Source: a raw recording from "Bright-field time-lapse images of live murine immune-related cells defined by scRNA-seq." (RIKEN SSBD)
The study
The depositors filmed single live mouse cells without labels, then isolated each with an automated cell picker and assigned its type by single-cell RNA sequencing. One set covers three cell lines (T cell, leukemia, hematopoietic progenitor); the other, including this movie, covers primary peripheral blood mononuclear cells (CD4+ T, CD8+ T and B cells).

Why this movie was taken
It is one recording of many in a collection pairing the bright-field appearance and behaviour of single cells with a sequencing-defined type. This cell was typed as a B cell. No treatment, stimulus or control is recorded; medium, temperature and substrate are unknown. Greyscale transmitted light, one focal plane, Nikon Ti2-E, 20x objective; brightness is optical contrast and depends on focus, not a reporter. One panel, 30 frames, 1 min apart, 0 to 29 min. The field is a 32 x 32 µm crop, enlarged 4x to 400 x 400 px (0.08 µm per pixel), with fixed contrast and no frames dropped or averaged. The crop appears re-centred on the cell in each frame (inferred), so travel across the dish cannot be read. Nobody chose this movie for an event; it may be uneventful.

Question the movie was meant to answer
What do the cell's outline, size, internal texture and surroundings look like over 29 min, and does any of these change?

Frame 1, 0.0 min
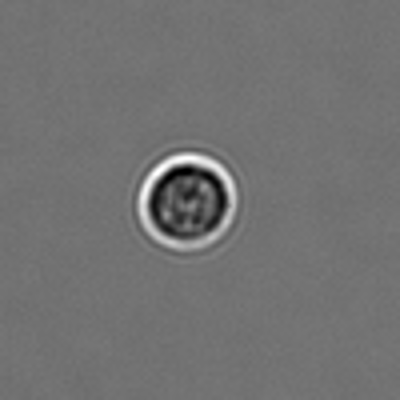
This cell is a mouse B lymphocyte from blood, alone in the field and identified by its RNA after filming. In other work, a resting B cell is mostly nucleus: dense, clumped chromatin fills the cell, leaving a thin rim of cytoplasm with a few mitochondria and little secretory membrane. Ezrin-family proteins, largely active at the membrane of resting lymphocytes, tie cortical actin to it and help keep the cell symmetrical, round and covered in short microvilli (PMC7073024). Chemokine or antigen-receptor signalling can loosen that cortex, so the cell polarises, crawls or spreads, and over many hours of activation it enlarges. With no stimulus recorded, the movie asks whether the cell holds its resting form or changes shape within half an hour.

At the start the cell looks quiescent and intact. Its outline is smooth and close to circular, about 6-8% longer than wide, and about 6 to 7.7 µm across depending on which edge of the refractive rim is taken, which suits a small, unactivated lymphocyte. It shows no uropod, lamellipodium or bleb, so cortical tension probably dominates and adhesion is weak. The mottled interior probably combines chromatin clumps with overlying organelles, though one unlabelled focal plane cannot separate them. The strong, even rim argues against a lysed ghost, but does not prove viability. No neighbouring cell is in contact.

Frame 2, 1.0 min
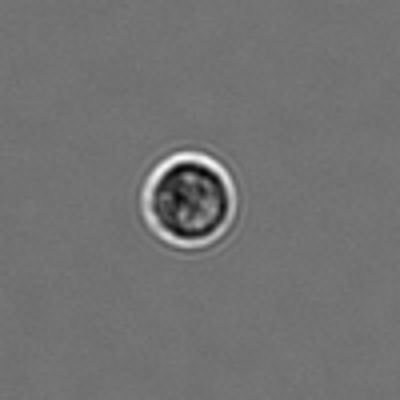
The B cell keeps its round, resting form, but the material seen through it is differently arranged a minute later. The dark and light patches that lay in a roughly symmetrical pattern now form a dark area on one side of centre and a paler area opposite, and the old pattern cannot be matched to the new one by a simple turn in the plane.

In other work, the large chromatin clumps of a quiescent lymphocyte move little relative to one another in a minute, so wholesale chromatin remodelling is unlikely. More probably the weakly held cell rolled, showing another face, or its mitochondria and other organelles shifted around the nucleus; a small focus change could add to either.

The cortex still seems to hold tension, since no protrusion or bleb forms. The cell has lost most of its slight oval shape and is only about 2-3% longer than wide. It is also perhaps 3% narrower on average, too little to call shrinkage.

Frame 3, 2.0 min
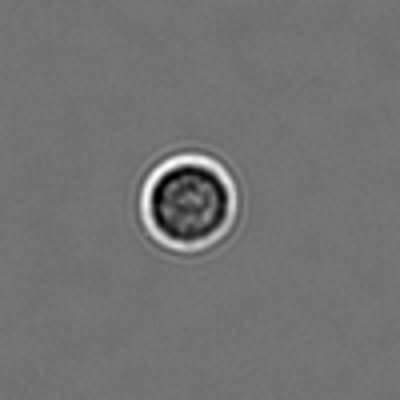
The B cell stays round and unpolarised while its visible contents rearrange again. The off-centre dark area and opposing paler area have given way to a finer, more even mottle with a small pale patch near the middle, so the lopsidedness at 1 min was not the start of a lasting front-rear axis.

A second reshuffle within a minute still fits a loosely held cell rolling or jostling, or organelles moving around a nucleus whose chromatin clumps keep their places. This time the dark band inside the cell edge has also thickened and the interior contrast has dropped, so a slight change in the cell's height relative to focus probably contributes more than it seemed to before. These causes cannot be separated here.

The cell measures about 7.7 µm to the outer rim, some 2% wider than a minute before and close to its starting width. With the rim and dark band strengthening together, focus is enough to explain this, so it is no sign of swelling or spreading. The margin is faintly angular but forms no bleb or protrusion, as expected if cortical tension is holding.

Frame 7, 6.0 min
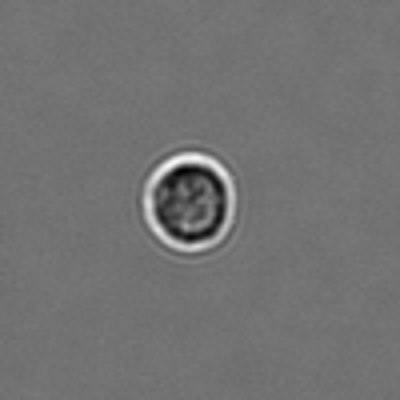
The B cell still has not polarised or spread, but its margin is flexing from minute to minute. By 4 min a flattening on one side leaves the cell about 6-8% longer than wide. By 5 min it is nearly circular again, and by 6 min it is oval by about the same amount with its long axis turned through nearly a right angle, so the two ovals do not share a front-rear axis. There is no net enlargement. These departures are a few tenths of a micrometre, close to the resolution limit, and none grows into a bleb, lamellipodium or uropod. Small, shifting differences in cortical actomyosin tension could produce them, but so could a slightly irregular cell turning to show another profile.

The interior does not rearrange at a steady rate: a pale central patch with a dark spot beside it remains recognisable from 2 to 3 min, then gives way to new patterns by 4 min and again later. That stop-and-start behaviour probably fits intermittent rolling of a weakly attached cell better than continuous churning, although organelle movement and focus drift remain possible.

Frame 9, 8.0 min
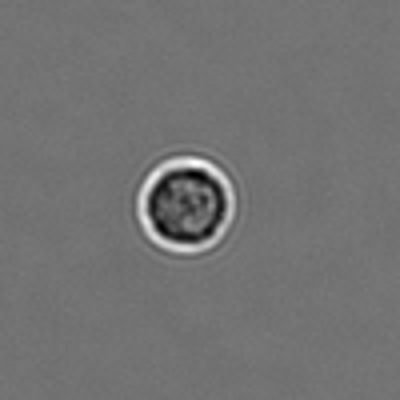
The B cell loses its slight oval shape and is nearly circular again by 7 min, remaining so at 8 min, so the elongation at 6 min was not the start of polarisation. The long axis shortened and the short axis widened by about 0.2 µm each, leaving the projected area about the same. A simple egg-shaped cell rolling end-on would show its narrow width all round, so this reciprocal change leans towards cortical tension rounding up a briefly deformed cell at constant volume. The shifts are at or below the resolution limit, and a less regular cell turning could still mimic them.

The contents were rearranged at both steps: a central dark band within a paler surround at 7 min gives way to off-centre dark spots beside a pale patch at 8 min. Because the interior changed again between 7 and 8 min while the outline stayed round, the internal movement does not require a visible shape change. Rolling or organelle movement remains likely.

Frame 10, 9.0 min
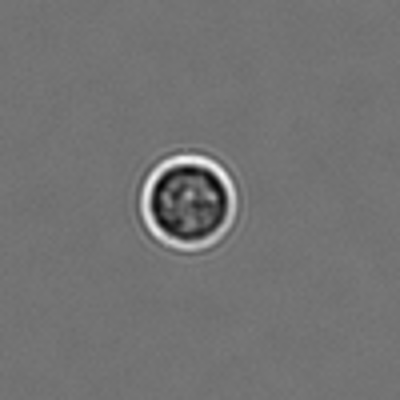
The B cell stays round for a third minute running while its contents rearrange again, so cortical tension is probably holding a stable, unpolarised shape around a moving or turning interior. The off-centre dark spots and broad pale patch seen at 8 min are replaced by several small pale patches, one near the centre and others close to opposite edges, with dark material between them. No simple in-plane turn matches the two patterns, so rolling out of the plane or organelle movement remains likelier than chromatin remodelling.

The contents have now changed at every step from 6 to 9 min, which weakens my earlier stop-and-start reading, since it rests mainly on the pause at 2-3 min.

The inner margin is smoother than at 8 min and the cell measures perhaps 2-3% narrower. That is within frame-to-frame variation and could reflect focus, so it is not evidence of contraction or volume loss.

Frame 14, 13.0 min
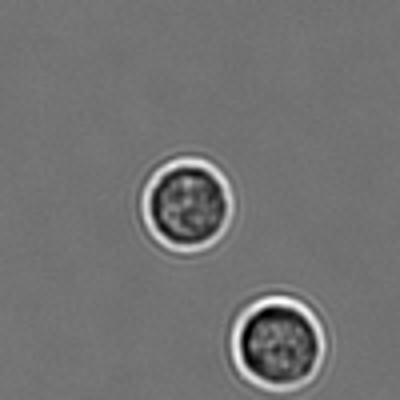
A second cell comes close to the B cell, yet neither shows the shape of a crawling lymphocyte. The newcomer appears at the field edge at 12 min, and by 13 min the two centres are about 13 µm apart, down from roughly 22 µm, with a clear gap of some 6 µm. Because the view follows the B cell, either cell could have moved. In other work, naive B cells crawl at about 8 µm per minute in lymph node follicles (PMC9627044) and T cells at more than 10 (PMC4865483), but lymphocytes crawling on a surface usually show a leading edge and uropod. Here the B cell and the visible part of the newcomer are round, so drift or rolling with weak adhesion is likelier than chemotaxis; a common drift of the dish would not close the gap. The newcomer's similar size suits another small lymphocyte, type unknown.

The B cell's contents keep rearranging each minute, already before the newcomer appears, so its arrival did not start this. The B cell is at its roundest from 10 to 12 min, and at 13 min it is about 2% narrower than at 9 min, a change small enough for focus to explain, with no sign of a response.

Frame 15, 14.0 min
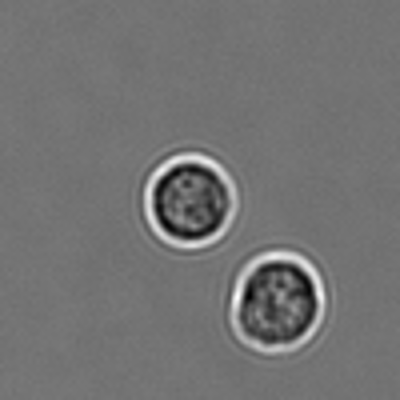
The neighbouring cell is now deforming as it nears the B cell, which makes active movement by that neighbour more plausible. It was almost round at 13 min; now it is about 10% longer than wide, with a flattened flank and a small notch in its trailing margin. The long axis lies roughly along its motion relative to the B cell. Actomyosin contraction in its cortex could produce this shape, so my preference for passive drift at 13 min is weaker. Still, it shows no clear lamellipodium or uropod, and an irregular cell turning could look similar.

The approach has slowed: the centres closed by about 2.6 µm, to 10.7 µm, against about 9 µm in the previous minute. The path points somewhat to one side of the B cell, giving no good evidence of attraction. A gap of roughly 3 µm remains, so contact cannot be inferred.

The B cell stays near 7.5 µm wide and unpolarised, with one faint corner on its margin and its contents rearranged again as before.

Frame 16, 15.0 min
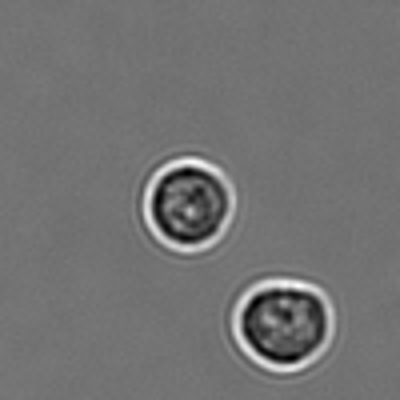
The neighbouring cell moves back from the B cell before touching it, which argues against a sustained attraction. The distance between centres grows from about 10.7 to 12.2 µm, widening the gap by roughly 1.5 µm, though the B cell could have contributed to the separation.

The neighbour's outline has also been redrawn. Its long axis has turned by about 70° and now lies across most of the relative movement, while the cell stays about 10% longer than wide with its projected area nearly unchanged. The trailing notch is gone and the flattened side is now elsewhere on the margin. Its alignment with motion at 14 min was therefore not a lasting front-rear axis. Shifting cortical contraction at constant volume could reshape it this way, but so could an irregular cell rolling, so active crawling remains unproven.

The B cell stays round and about 7.5 µm wide, its contents rearranged again around a small pale central spot. It shows no polarised response to the neighbour's approach or retreat.

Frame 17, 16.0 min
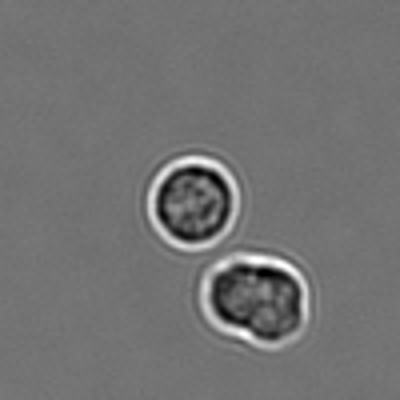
The neighbouring cell is now strongly reshaping itself, so contraction and flow within its own cortex are the likelier cause and simple rolling is weakened. Within a minute it goes from a blunt oval, about 10% longer than wide, to a cell about a third longer than wide, with a deep notch setting off a rounded lobe on the side away from the B cell. An elongated cell seen end-on at 15 min should have looked narrower than it did. Local actomyosin constriction could squeeze out such a lobe, though a bleb or early cell damage is possible.

Its long axis lies roughly along its motion relative to the B cell, with the lobe toward the rear, as in an amoeboid lymphocyte, but this alignment may again be brief. The retreat has reversed: centres close from about 12 to 9 µm, leaving a visible gap of about 1-1.5 µm.

The B cell stays round, its contents rearranged as before, with no visible response.

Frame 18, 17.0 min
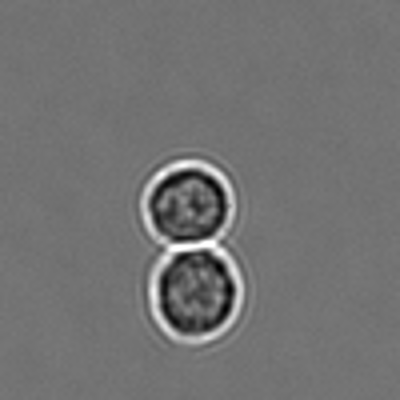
The neighbouring cell closes the last gap and the two cells now press together along a short, nearly straight face about 4 µm long, with their centres down from about 9 to 7 µm. This pair formed by meeting, so its doublet shape is not division. Receptor-ligand adhesion could hold the face flat, but simple pushing could too; merging of the two refractive rims exaggerates it, so neither bonding nor an immune synapse is established.

The neighbour has lost its notch and lobe and is now roughly egg-shaped, about 10-15% longer toward the B cell. That rapid recovery makes the early damage I considered at 16 min less likely and fits a cortex that contracts and relaxes. It has also swung nearly 30° around the B cell, so the approach was not direct.

The B cell, nearly circular since 7 min, is flattened on the contact side and about 7% longer parallel to the shared face than across it. It is probably yielding passively, since it extends no protrusion, though it took on ovals this slight when no cell touched it. Its contents rearranged again, as before contact.

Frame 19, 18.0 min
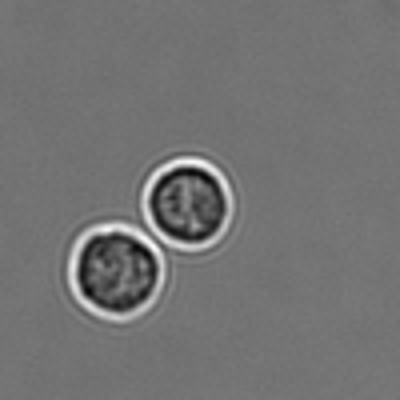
The two cells have given up their flat contact within a minute, which argues against a stable adhesive face or immune synapse. Their centres move apart from about 7 to 7.8 µm and a thin dark line now separates their rims. They almost touch, so a narrow bridge or microvillar tether below the resolution limit remains possible.

The neighbour has also swung about 50° around the B cell, some 6-7 µm relative to it. It could have slid or rolled around the surface, or detached and returned between frames. Either suggests weak holding, though rotation of a loosely attached pair could contribute. The neighbour is nearly as wide as long again but angular, flatter on the side facing the B cell and with a small indentation in its inner margin, which fits continued cortical remodelling.

The B cell springs back to a nearly circular outline, supporting passive, elastic yielding at 17 min. Its contents rearrange again, into a pale band between darker areas, as they did before contact, and it still shows no polarised response.

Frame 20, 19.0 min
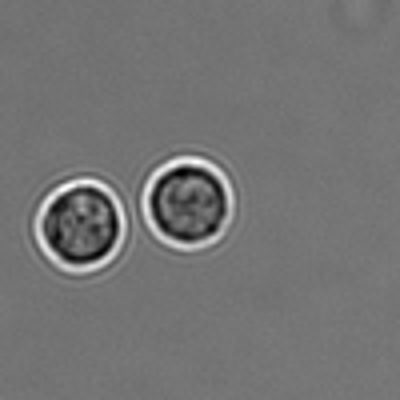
The two cells are now visibly apart, so whatever held them at 17 min was weak and brief. Their centres move from about 7.9 to 8.7 µm, opening a gap of roughly 1.3 µm with no visible bridge. A thin membrane tether could still escape this resolution, but a lasting synapse is now very unlikely. The neighbour also shifts some 4-5 µm relative to the B cell, swinging about 30° around it, so separation is not a straight recoil.

The neighbour rounds up from its angular form and narrows by about 6%. Relaxing local contractions in a cortex under tension could do this, with the cell becoming taller, though rolling or focus could contribute. A paler strip outside a dark arc on its side away from the B cell may be a cytoplasmic cap beside the nucleus.

The B cell stays round and about 7.5 µm wide, unchanged from a minute before, its contents rearranged again, with no sign that the touch triggered spreading or polarity. A faint, out-of-focus object at the field edge cannot be identified.

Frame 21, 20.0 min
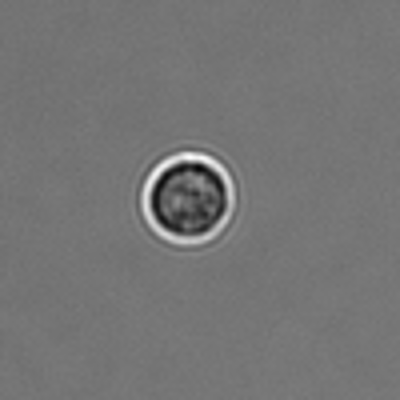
The two cells have parted completely, so their contact at 17 min left no lasting adhesion. The neighbour is gone within a minute, without a blurred remnant or debris that would suggest lifting out of focus or lysis, and the remaining cell has not grown as fusion or engulfment would require. From 8.8 µm, the centres must now be at least about 19 µm apart, a relative move of 10 µm or more, comparable to the fast approach at 12-13 min. Rapid amoeboid crawling could achieve this, but so could fluid carrying a loosely held cell. The faint edge object left too, so the B cell itself may have moved.

Centring suggests that the remaining cell is the B cell; similar size and changing contents cannot exclude a tracking swap. It is round, unpolarised and about 7.5 µm wide. Its contents have rearranged again, as they did before the encounter, so if it is the B cell, the brief touch has produced no visible activation.

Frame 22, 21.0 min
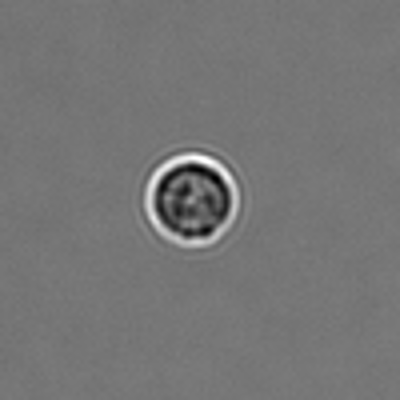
The centred cell, probably still the B cell, now has a low bulge on one side of its otherwise round margin. It is about 3 µm wide, flanked by slight shoulders and raised only a few tenths of a micrometre, near the resolution limit but more sharply local than the earlier flattenings and corners. A patch of weaker cortex yielding to internal pressure could produce it, as in an early bleb, and so could a small actin-driven ruffle. Alternatively, the cell may have rolled an existing irregularity into profile. Two dark spots sit just inside the bulge, perhaps organelles or a refractive effect of the curved edge.

The cell remains about 7.5 µm across, without polarity or spreading, and its contents have rearranged again. The bulge appears four minutes after contact, too loose a link to call a response. The neighbour also had notches and bumps, so a tracking swap remains possible.

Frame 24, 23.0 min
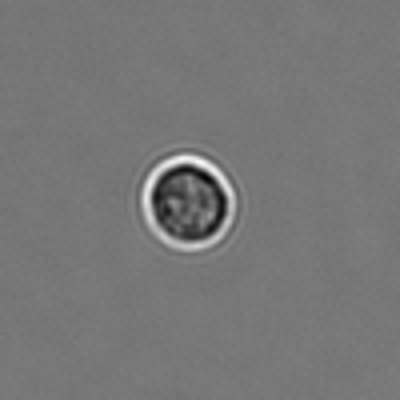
The centred cell, probably still the B cell, loses its low bulge within a minute, so the bulge was not the start of a growing protrusion or a lasting polarity. By 22 min that margin is nearly smooth, while a faint shoulder shows on roughly the opposite side. By 23 min the shoulder has gone too, and a different flank is flattened over a few micrometres, ending in a blunt corner.

In other work, small blebs often retract within a minute or two as actin and myosin rebuild the cortex beneath them (PMC4632591), so a brief bleb remains possible. Shifting cortical tension could also move these shallow deformations around the edge, as could a slightly irregular cell rolling. The contents are rearranged at both steps, which keeps rolling likely.

The flattening leaves the cell about 7.3 by 7.8 µm, as oval as it was at 4 and 6 min, with its average width unchanged, so it shows no clear swelling or spreading. No neighbour returns, so contact is not needed for this latest flattening.

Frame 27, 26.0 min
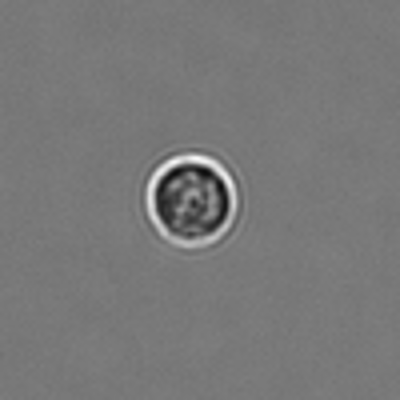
The centred cell, probably still the B cell, regains a nearly circular outline by 24 min, so the flat flank and blunt corner at 23 min did not mark a developing front or rear. A lower, subtler flattening then appears on a different flank at 25 min, and a trace of it remains there at 26 min. Brief local differences in cortical tension could produce these dips and let them relax, as could a slightly irregular cell turning. The cell stays about 7.2-7.6 µm across, so it neither spreads nor swells measurably.

Its contents rearrange at every step: pale patches around small dark spots at 24 min give way to a pale central bar, then to a dark central spot partly ringed by paler material. Rolling or organelle movement remains likely. Nine minutes after the contact, and with no neighbour in view, the cell still shows no lasting polarity, though early receptor signalling would be invisible here.

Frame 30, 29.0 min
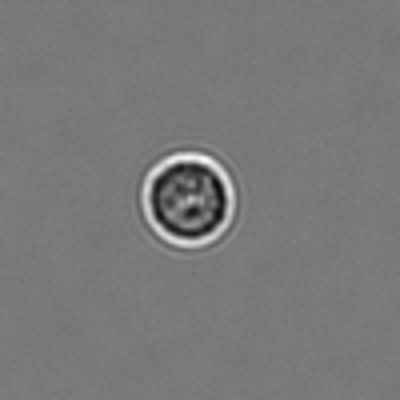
The centred cell, probably still the B cell, ends the movie as a round, unpolarised lymphocyte with turning or shifting contents. A pale crescent lies just inside one margin at 27 min and is gone by 28 min, perhaps organelles or a refractive edge effect.

Between 28 and 29 min, a compact dark body about 1 µm from the centre swings some 50° around it. Its pale neighbours on both sides, and some of the other dark patches, shift the same way, and the whole pattern matches best after a turn of about 60-65°. The match is imperfect, but it is closer than nearly all pairs of unrelated moments in this cell, which favours the whole cell or its nucleus rotating over organelles moving independently, at least for this step. The dark body may be a chromatin clump or an organelle.

The cell stays about 7.3-7.7 µm across, with only slight corners on its margin at 29 min. Twelve minutes after contact, it shows no lasting spreading, enlargement or polarity; half an hour is too short to exclude activation.

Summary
A resting blood B cell is mostly nucleus beneath a tense actin cortex, which in other work keeps it round until signals loosen it. This cell held that form. It averaged about 7.3-7.8 µm across from 0 to 29 min, with no lasting front, rear or spreading. Its margin flexed slightly (oval by about 6-8% at 0, 4, 6 and 23 min in differing directions, with a low bulge at 21 min), largely recovering within about a minute each time, probably through shifting cortical tension or rolling. Its contents looked different at nearly every minute, except from 2 to 3 min. A weakly held cell or nucleus turning is a plausible cause, supported by the rotation of about 50-65° at 28-29 min, though most steps fit no simple in-plane turn, and organelle movement and focus may contribute.

A second cell entered at 12 min, reshaped strongly at 16 min, pressed against the B cell at 17 min, was apart by 19 min and gone by 20 min. The B cell flattened slightly at contact and had rounded by 18 min, suggesting elastic yielding. No visible activation followed, although a tracking swap at 20 min cannot be excluded.

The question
The movie answers the descriptive question clearly but the causes only partly. Outline changes little: the cell is close to circular in most frames, with brief ovals or bumps at 0, 4, 6, 17, 21 and 23 min. Size shows a slow drift: the outer rim is about 3% narrower in the last ten minutes than in the first ten, but the inner edge only about 1.5%, and the rim fades slightly as well. Focus could explain this, so it is not convincing shrinkage, and there is no growth. Internal texture changes throughout, without a clear trend, and one plane cannot tell rolling from organelle movement. The surroundings change most: they are empty until 12 min, occupied by a neighbour until 19 min, and empty again from 20 min. Travel across the dish, viability and early signalling cannot be read.

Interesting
1. The neighbour deforms much more than the B cell in the same medium, becoming about a third longer than wide with a lobe at 16 min and nearly round by 19 min. This need not mean a primed or stressed cell: three other sequenced B cells in this collection also taper or change shape briefly, one of them becoming two-lobed and about half again as long as wide for a single minute before rounding up. A CD4+ T cell from the collection, by contrast, stays elongated and irregular for most of its movie. I am fairly sure of the reshaping, unsure of the cause. Filming with a myosin inhibitor and a viability dye, then sequencing both cells, would test this.

2. The cells touch at 17 min and separate within two minutes, with a swing around the B cell. This suggests weak adhesion, without a stable synapse. I am fairly confident it was brief, but hidden tethers remain possible. Faster imaging with membrane dye, calcium reporters and integrin blockade could separate scanning from passive collision.

3. The contents keep changing inside a round outline, possibly because the cell or nucleus rotates. Successive minutes resemble each other hardly more than widely separated ones, so one frame a minute is too slow to follow the motion. Two other B cells in the collection change their contents similarly fast, so this is not peculiar to this cell. My confidence in rotation is moderate for 28-29 min and low elsewhere. Labelled DNA, mitochondria and surface beads, imaged in three dimensions every few seconds, would distinguish whole-cell rolling, nuclear rotation and organelle movement.

